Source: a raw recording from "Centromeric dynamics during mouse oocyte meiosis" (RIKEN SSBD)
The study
Confocal time-lapses of mouse oocytes in meiosis, on SUMO, PIAS ligases, Sgo2 and PP2A at centromeres, and on centromeric cohesion.

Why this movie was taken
It is one of several recordings of oocytes expressing dominant-negative PIAS tethered to kinetochores through a Rec8 fragment fused to CENP-C. By their names, some carry a cleavable fragment and others a non-cleavable one. This oocyte expresses the non-cleavable version, mNeonGreen-PIAS(dn)-Rec8f(nc)-CENP-C. Left panel: fluorescence, a maximum projection of 10 planes 2.6 µm apart, with the fusion in green and H2B-mCherry (chromosomes) in magenta. Right panel: transmitted light, middle plane only. Each field is 30 µm wide, 0.119 µm per pixel. 147 frames, about 6.02 min apart, cover 0 to 879 min; the meiotic stage at time 0 is not recorded. Depth is lost in the projection. Images are smoothed, with one fixed contrast per channel, so a weak channel can show mostly background; bleaching is uncorrected. Four frames are missing and black. Jumps of the whole field are probably microscope re-centring. The recording was not selected for what it shows and may be uneventful.

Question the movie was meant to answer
With this non-cleavable fusion, where is the green signal over time, and how do the chromosomes behave during meiosis?

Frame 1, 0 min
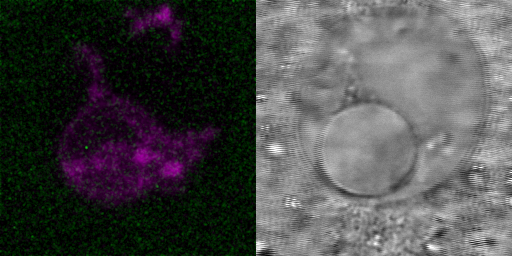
This oocyte is still in prophase I: the nuclear envelope encloses a clear germinal vesicle about 22 µm across, holding a compact nucleolus about 11 µm wide. H2B-mCherry shows that the bivalents have not condensed into separate bodies. Much of the chromatin drapes over the nucleolus, with strands reaching into the nucleoplasm and a separate patch farther off. The brightest clumps are probably clustered pericentromeric heterochromatin.

When meiosis resumes, the envelope normally breaks down, the chromosomes condense, and a spindle aligns the bivalents. Separase then cleaves Rec8 cohesin along the arms, separating homologues, while Sgo2-PP2A protects centromeric Rec8 so that sister chromatids stay together until meiosis II.

The experiment targets SUMO ligation at the centromere. CENP-C should anchor dominant-negative PIAS at kinetochores, presumably opposing endogenous PIAS there. Because separase should not cut this Rec8 linker, the mNeonGreen-PIAS should stay tethered through anaphase I, whereas a cleavable version should be released.

For now the fusion forms no convincing centromeric foci. The mNeonGreen channel is speckled noise, and its one bright point, too small to trust, lies alone. The fusion may be scarce or not yet concentrated at centromeres; this frame cannot tell which.

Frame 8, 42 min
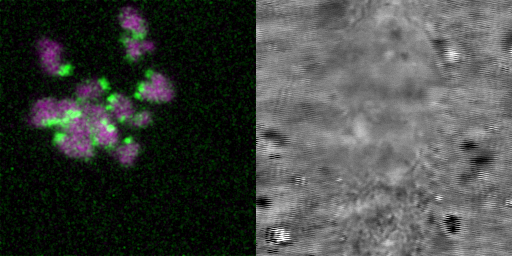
The oocyte has resumed meiosis and entered prometaphase I. At 12 min the germinal vesicle and nucleolus were intact; by 18 min both had gone, while the chromatin still hung in strands around the space the nucleolus had filled. Envelope breakdown therefore falls between 12 and 18 min. Cdk1 activation probably drove envelope disassembly, nucleolar dissolution and condensation together. The chromatin condenses into bivalents over the next frames, and by 42 min these are shorter, rounder and more distinct, but still scattered, with no metaphase plate.

The PIAS fusion now marks discrete foci, many at chromosome ends, as expected for CENP-C targeting to mouse telocentric centromeres. They are barely detectable at 18 min, clear by 24 min and bright by 30-42 min. Envelope breakdown may have admitted cytoplasmic fusion, or mitotic kinases may have promoted CENP-C binding; continuing translation could add to the rise.

The outer bivalents point their foci toward the cluster's centre, perhaps because kinetochores are engaging a young microtubule ball, which is unlabelled here. The tethered PIAS(dn) has not visibly blocked condensation. Separase cleavage is not yet tested.

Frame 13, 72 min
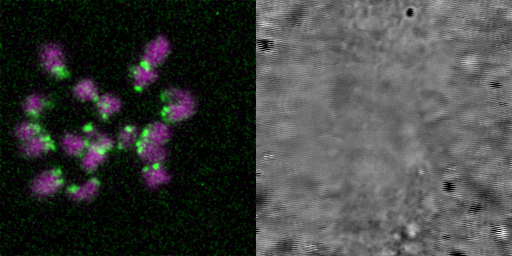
The oocyte is still in prometaphase I, and its bivalents are spreading apart. The crowded group seen at 42 min loosens gradually, mostly from 54 min on. By 72 min many bivalents form an irregular ring about 20 µm across, with a few inside it that may lie above or below in the projection.

Most outer bivalents keep their PIAS-fusion foci on the inner side and their arms outward, which strengthens the earlier idea of an unlabelled microtubule ball at the centre. In other mouse oocytes, the growing ball carries chromosomes to its surface, where they form a belt before aligning; chromokinesins pushing on the arms probably contribute. Where several foci share a bivalent's inner face, its homologous centromeres are probably not yet pulled toward opposite poles.

The fusion remains concentrated at centromeres, with no clear further brightening. Tethered PIAS(dn) therefore has not prevented this dispersal, but biorientation and separase cleavage remain untested.

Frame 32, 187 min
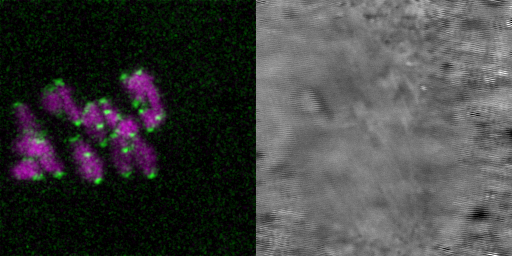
The oocyte is biorienting its bivalents, moving into late prometaphase I. They stay dispersed until about 108 min, then gather by 132 min into a loose belt about 10 µm deep. This probably reflects the unlabelled microtubule ball elongating into a bipolar spindle, although rotation of the group in the projection could contribute.

From 151 min, PIAS-fusion foci increasingly sit at opposite ends of bivalents rather than sharing an inner face. By 187 min several bivalents are stretched along roughly the same tilted axis, which suggests that homologous kinetochores are being pulled toward opposite poles. The bivalents remain joined under this tension, as expected if arm cohesin still holds their chiasmata.

Alignment is incomplete: one bivalent lies apart at 169 min, and the group is still staggered at 187 min. The fusion remains at centromeres, so tethered PIAS(dn) has not prevented biorientation of these bivalents. Smaller individual foci may reflect centromeres separating or bleaching, rather than loss.

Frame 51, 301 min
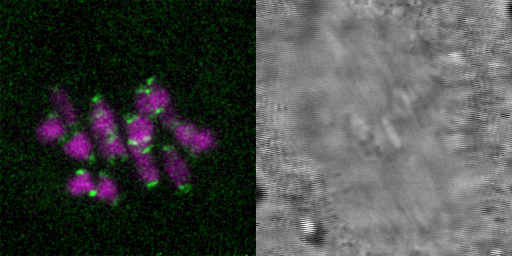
The oocyte remains in late prometaphase I: its bivalents keep biorienting but still form no stable metaphase plate. Transmitted light now supports the inferred bipolar spindle, with faint fibres running along the bivalents' tilted axis in a granule-poor zone, clearest at 241 and 265 min.

Alignment does not progress steadily. The bivalents spread along that axis by 223 min, gather partly by 265-283 min while one remains toward a pole, and are staggered again at 301 min. Kinetochores are probably still correcting attachments and balancing poleward pull against polar ejection forces, although spindle tilt could exaggerate the scatter. Several bivalents carry PIAS-fusion foci at opposite ends without splitting, so their chiasmata appear to hold and anaphase has not begun.

The fusion persists at centromeres, with no clear loss. Tethered PIAS(dn) could be impairing alignment, but slow congression is also common in mouse oocytes, and a control would be needed to tell.

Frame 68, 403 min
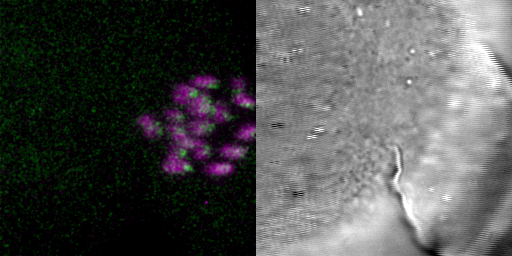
The oocyte completes alignment and then carries out anaphase I, splitting its chromosomes into two sets. The bivalents remain stretched and staggered through 349 min. By 361-367 min most form a tighter band with PIAS-fusion foci along both faces, and from 373 to 385 min the band opens into an array of about 20 bodies, matching 20 bivalents, probably as the spindle turns in view.

Rows begin to part at 391 min, and by 397 min two groups lie with centres about 13 µm apart, sharing the H2B signal almost equally. On many chromosomes the fusion focus leads, facing away from the other set, as expected when kinetochores are pulled to opposite poles after separase cuts arm Rec8. A few bodies are still between the sets. This is about 6.3 h after envelope breakdown.

At 403 min, after an abrupt shift of the field, only one set is in view and the H2B signal is half that at 397 min. A membrane fold beside it is probably the first polar body furrow, with the chromosomes on the clear side of the fold.

Foci persist through the separation, dimmer but on most chromosomes. That suits a tether separase cannot cut, and neither imperfect alignment nor PIAS(dn) blocked anaphase onset.

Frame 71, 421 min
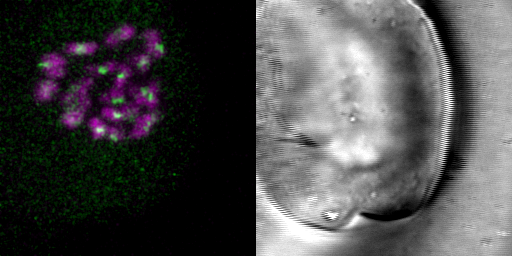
The oocyte has finished anaphase I and is extruding a polar body. One set of chromosomes is in view, carrying little more than half of the H2B signal that the two sets had together. It lies within a rounded lobe that is separated from the granular cytoplasm by folds: small lobes meet at a cleft at 409 min, a cleft faces the chromosomes at 415 min, and by 421 min the lobe is at least 20 µm across, with indentations still on its margin. Actomyosin contraction probably drives this. The lobe is probably the first polar body, although its whole neck is never in view.

The set stays together as roughly 18-20 bodies in a loose ring around inner members, as expected of 20 dyads viewed along the spindle axis. A body about 15 µm away at 409 min, at the edge of the field, may belong to the other set or lag behind it.

PIAS-fusion foci are crisp, some paired as if marking sister centromeres, and at 421 min their contrast is close to that before anaphase. The non-cleavable tether therefore outlasts homologue separation; the sharper signal may reflect focus rather than new loading.

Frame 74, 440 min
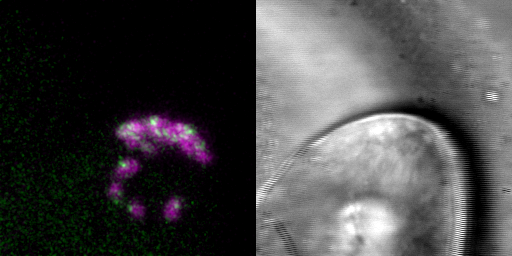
The chromosome set in the lobe, probably the first polar body's, is gathering beneath its cortex. At 427 min the chromosomes are still loosely spread, with three bodies apart from the rest. By 440 min most form a dense curved band about 11 µm long, following the underside of the domed lobe, while at least four bodies trail from it toward the interior. Late in anaphase I each set is drawn together at its pole, and this clustering fits that, with the trailing dyads not yet gathered. With 433 min missing, the tightening could also partly reflect the earlier ring turning edge-on.

The other set, which should remain in the oocyte, is out of view, so what is seen here reports only one product of the division.

PIAS-fusion foci persist along the band and on the trailing bodies. After separase activation, the non-cleavable fusion is still on these centromeres. The stragglers could reflect the earlier poor alignment, PIAS(dn), or simply the chromosome arrangement of a polar body, which one oocyte cannot distinguish.

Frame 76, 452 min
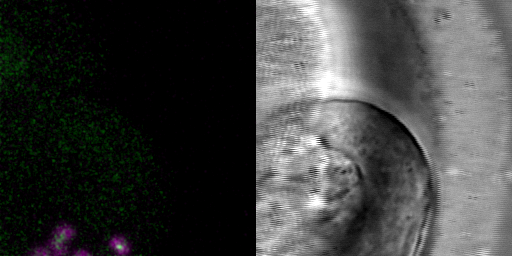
The lobe now reads as a separate small cell, probably the first polar body, and its chromosomes lie in a shell beneath its cortex. At 446 min they form an arc at least 18 µm long just under the membrane, with a smaller group inside it. The band at 440 min was about 11 µm, so the set has either spread or is being seen from another side; in a rounded, unanchored polar body, rotation would do this easily.

By 452 min the arc has gone from view and only about four bodies show at the field's edge, while the lobe itself has moved just a few micrometres. Rotation or a focus jump is more likely than transport. The lobe is about 26-28 µm wide and abuts a larger granular cell, presumably the oocyte, with a smooth margin between them. Within it, a granule-poor cap borders a granular interior along a sharp curve, perhaps an actin-rich cortex excluding organelles.

The PIAS fusion still marks visible chromosomes, with one particularly bright focus at 446 min, so the tether persists there; the rest cannot be assessed.

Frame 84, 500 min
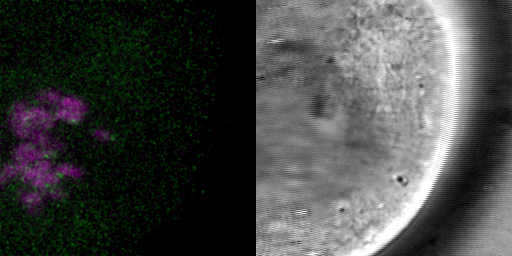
The division leaves two chromosome groups, and the view probably passes from one to the other. Through 476 min the chromosomes in the polar-body-like lobe are compact: an open cup about 11 µm wide at 470 min, and a ring about 10 µm across with members inside at 476 min. Without a working spindle, a polar body's chromosomes commonly stay as such a cluster. PIAS-fusion foci on them are bright and numerous.

Between 482 and 494 min this group slides out of the field, and faint, out-of-focus bodies appear elsewhere at 494 min. At 500 min the chromosomes are dimmer and more open, and they sit inside a cell whose margin is much more gently curved and whose cytoplasm is granular and streaked. These are more likely the dyads retained in the oocyte, brought into view by re-centring, than the same cluster dispersing. The change of group cannot be followed directly.

The fusion foci are much weaker at 494-500 min as H2B also dims and blurs. Defocus and a different set of chromosomes can explain this, so it is not evidence of release.

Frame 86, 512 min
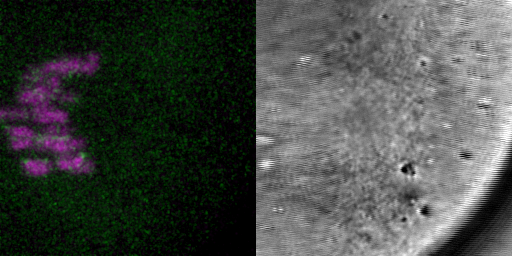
The oocyte appears to be assembling its second meiotic spindle, about 2 h after anaphase I. As H2B sharpens from 506 min, the chromosome group resolves into slender elongated bodies, and by 512 min several lie roughly parallel in a staggered stack about 14 µm deep. Their total H2B signal is about half that of both sets at 397 min, as expected for the dyads kept in the oocyte. Sister kinetochores should now be captured from opposite poles, and the parallel arrangement suggests that spindle forces already act along one axis, although the spindle is unlabelled.

Rows up to about 6 µm long probably contain neighbouring dyads or stretched sisters lying end to end. Two bodies in the lowest row are separated by a narrow gap, with PIAS-fusion foci toward their outer ends; they could be parting sister chromatids or simply neighbours.

The fusion is still detectable at a few chromosome ends, though dimmer than on the polar-body chromosomes at 476 min. Focus, bleaching and the different chromosome set confound any loss. The oocyte margin is smooth and well away from the chromosomes.

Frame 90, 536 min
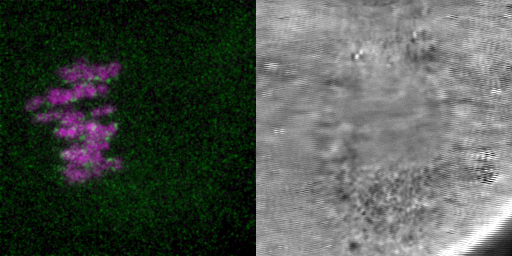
The oocyte is congressing its dyads onto a metaphase II plate. They are staggered at 518 min and form a bowed stack at 524 min. By 530 min most are side by side, with some PIAS-fusion foci along the pole-facing sides, as expected if sister kinetochores now pull in opposite directions. One body lies about 3 µm off toward a pole at 530 min and is no longer separate at 536 min, so it may have congressed back. Two or three still protrude poleward.

Faint fibres now run parallel to the chromosomes through a granule-poor zone, supporting a bipolar spindle that excludes organelles. The gap seen at 512 min did not grow into two sets, so those bodies were probably neighbours or stretched sisters.

Fusion foci are clearer than at 512 min, so that dimming was partly focus, but they remain weaker than before anaphase I. Bleaching, smaller centromere groups or partial loss could all contribute. A mature mouse oocyte normally arrests here, at metaphase II, until fertilisation, so the system should now hold its plate rather than divide.

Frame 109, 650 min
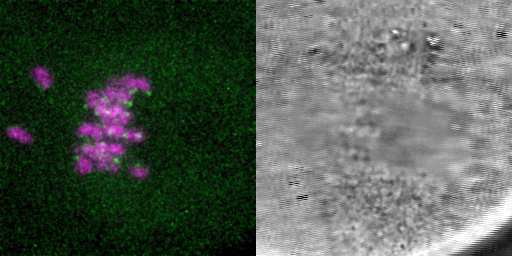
The oocyte is in a metaphase II-like state but does not hold every chromosome on the plate. Most stay at the spindle equator without anaphase, while bodies appear off the plate, first on one side at 554 min and on both by 572 min, reaching two per side at 614 min. At 650 min, two lie about 10-11 µm toward one pole and another sits just off the opposite face.

These bodies are about 2-3 µm long, and each typically carries only about 3% of the visible H2B signal. A dyad among 20 should carry about 5% and a single chromatid about 2.5%, so many are probably single chromatids, released when centromeric cohesion failed early; small dyads would look similar. Bodies on both sides fit sisters going to opposite poles. At 590 min one carries its PIAS-fusion focus on the poleward end. Some may rejoin the plate, though identities and depth cannot be followed.

Fusion foci persist at centromeres. Tethered PIAS(dn) might weaken centromeric cohesion or attachment correction, but spindle forces during a long arrest, or imaging stress, could also pull sisters apart. Absence of anaphase is now expected, because metaphase II arrest is normal.

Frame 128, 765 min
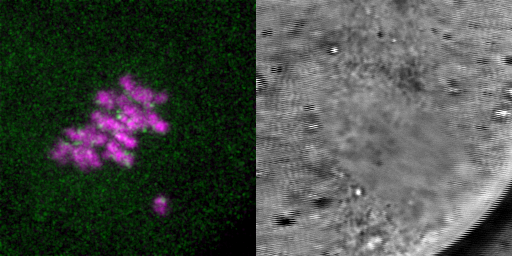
The oocyte remains in metaphase II-like arrest, but its spindle is turning. The chromosome band tilts by roughly 30-45°, mostly between 692 and 716 min, and the granule-poor zone and faint fibres tilt with it, so one pole now points more directly at the nearest cortex. Actin-driven spindle positioning could do this, although rotation of the whole cell would look the same. The band comes only about 2 µm closer to the cortex.

Alignment stays incomplete. Single bodies appear on both sides of the band through 759 min, whereas at 765 min only one is visible, on the cortical side about 11 µm from the band's centre. The other may have rejoined the band or left the field. The stray body's fusion focus does not clearly lead toward the pole, which weakens my idea that the strays are pulled there by their own kinetochores.

The main group never splits into two sets, as expected of an unfertilised oocyte held at metaphase II. The strays are better explained by lost sister cohesion or faulty attachment, and PIAS(dn) cannot be blamed without a control. Fusion foci persist but are dimmer at 765 min, when H2B also softens, so release is not shown.

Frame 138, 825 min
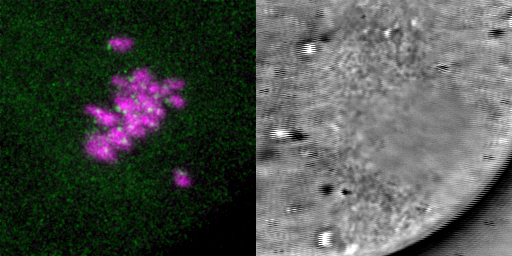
The oocyte remains in metaphase II-like arrest: most dyads stay on the plate, while a few bodies stand off it. At 777 and 813 min several chromosomes lie parallel along the spindle axis, and the main group never splits into two sets.

A cortical-side body lies about 10-11 µm from the plate's centre at 777 min and from 807 to 825 min. Between 789 and 801 min one is only about 6-8 µm away, perhaps the same body on an excursion toward the plate. From 777 min its focus repeatedly faces the plate, which argues against simple poleward pulling. It may sit at or beyond the pole, kinetochore inward and arm pushed outward. An interior-side body seen through 801 min is gone by 807 min, perhaps recongressed. Another has stood off the plate's interior edge since 789-795 min and is still there at 825 min, its focus toward the interior pole.

Such bodies leaving and returning are known from mouse eggs with experimentally reduced Rec8, where scattered single chromatids often realign at the equator (PMC9858517). Fusion foci are crisp again, so the 765-min dimming was probably focus. The band's tilt fluctuates without sustained further turning.

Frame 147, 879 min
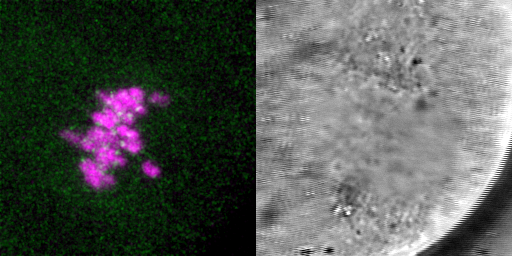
The oocyte ends the recording still in metaphase II-like arrest, about 8 h after anaphase I. Most chromosomes stay at the equator of the granule-poor spindle zone, never forming two segregating sets, and no second polar body furrow appears, as expected without fertilisation.

Congression still works. The far cortical-side body is about 11 µm from the plate's centre at 831 min, 8 µm at 837 min and 6 µm at 843 min, and it no longer stands apart by 855 min. The interior-side body stays about 7-8 µm away through 843 min and has joined the plate by 849 min. Both were probably recaptured, weakening my idea of one stranded beyond the pole, though identities are uncertain. Other single bodies stand off the cortical face in almost every frame from 831 min, with foci facing the plate at 861 min but outward at 867 min. Unstable attachment would explain this, particularly if they are single chromatids that cannot biorient without a sister.

PIAS-fusion foci persist on chromosomes to the end, so some fusion has outlasted anaphase I. Showing that this is due to the non-cleavable linker, or blaming PIAS(dn) for the strays, needs controls.

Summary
Meiotic spindles pull kinetochores poleward while cohesin resists; separase normally cuts arm cohesin at anaphase I, and Sgo2-PP2A protects centromeric cohesion until meiosis II. This oocyte began in prophase I and broke down its germinal vesicle between 12 and 18 min. Its bivalents condensed as the PIAS fusion appeared at centromeres, spread into a ring by 72 min, bioriented from 151 min, and aligned unevenly until 367 min.

Anaphase I follows at 391-397 min, about 6.3 h after envelope breakdown. At 397 min two chromosome sets lie about 13 µm apart, each with half of the H2B signal. From 403 to 482 min the view follows one set in a rounded lobe 26-28 µm wide, probably the first polar body. From about 500 min it shows a set with half the earlier H2B signal on a new spindle, probably the oocyte's dyads. They form a plate by about 536 min and stay in metaphase II-like arrest to 879 min, as expected without fertilisation. The switch between the two sets was not followed directly.

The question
Largely answered. The fusion shows no convincing foci at 0 min, is barely visible at 18 min and clear from 24 min. It sits at opposite ends of stretched bivalents, on the leading ends of many separating chromosomes at 397 min, and on the chromosomes of both later groups. It therefore survives anaphase I, as expected of a tether separase cannot cut. Foci in the late oocyte are roughly 60-75% of their pre-anaphase contrast; bleaching, focus, smaller centromere groups or partial loss could explain this.

Persistence alone does not prove resistance. In the cleavable recordings compared, foci dim at anaphase in one oocyte but stay clear in two others, and two other non-cleavable oocytes also dim and keep foci. Cutting may be incomplete, or the cleavable fragment may be protected at centromeres.

The chromosomes condense, biorient, congress imperfectly and segregate homologues, so PIAS(dn) blocked none of these steps. Bodies then repeatedly leave the metaphase II plate (554-879 min). Off-plate bodies also appear in the cleavable series, and no oocyte without PIAS(dn) is available here, so neither the linker nor PIAS(dn) can be blamed.

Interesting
The bodies off the late plate typically carry about 3% of the visible H2B, nearer to the 2.5% expected of a single chromatid than the 5% of a dyad. Sister cohesion may be failing early. In mouse eggs with reduced Rec8, single chromatids scatter and often realign in the same way (PMC9858517). Confidence is high that they are misaligned, moderate that many are chromatids. Spreads with centromere counts, plus Rec8 and Sgo2 staining, would tell.

Human cells lacking PIASγ fail the opposite way, with a prolonged metaphase block and sisters that stay together (PMC1762334). If the strays are chromatids, tethered PIAS(dn) does not simply reproduce that defect. An oocyte with the same tether but no PIAS(dn) would test whether PIAS matters here at all.

Centromeric foci first appear as the nuclear envelope breaks down. Cytoplasmic fusion may gain access then, or kinases may promote CENP-C binding. The timing is secure, within the 12-24 min window; the cause is not. Adding a nuclear localisation signal, or inhibiting Cdk1 or Aurora kinases around breakdown, would separate these.

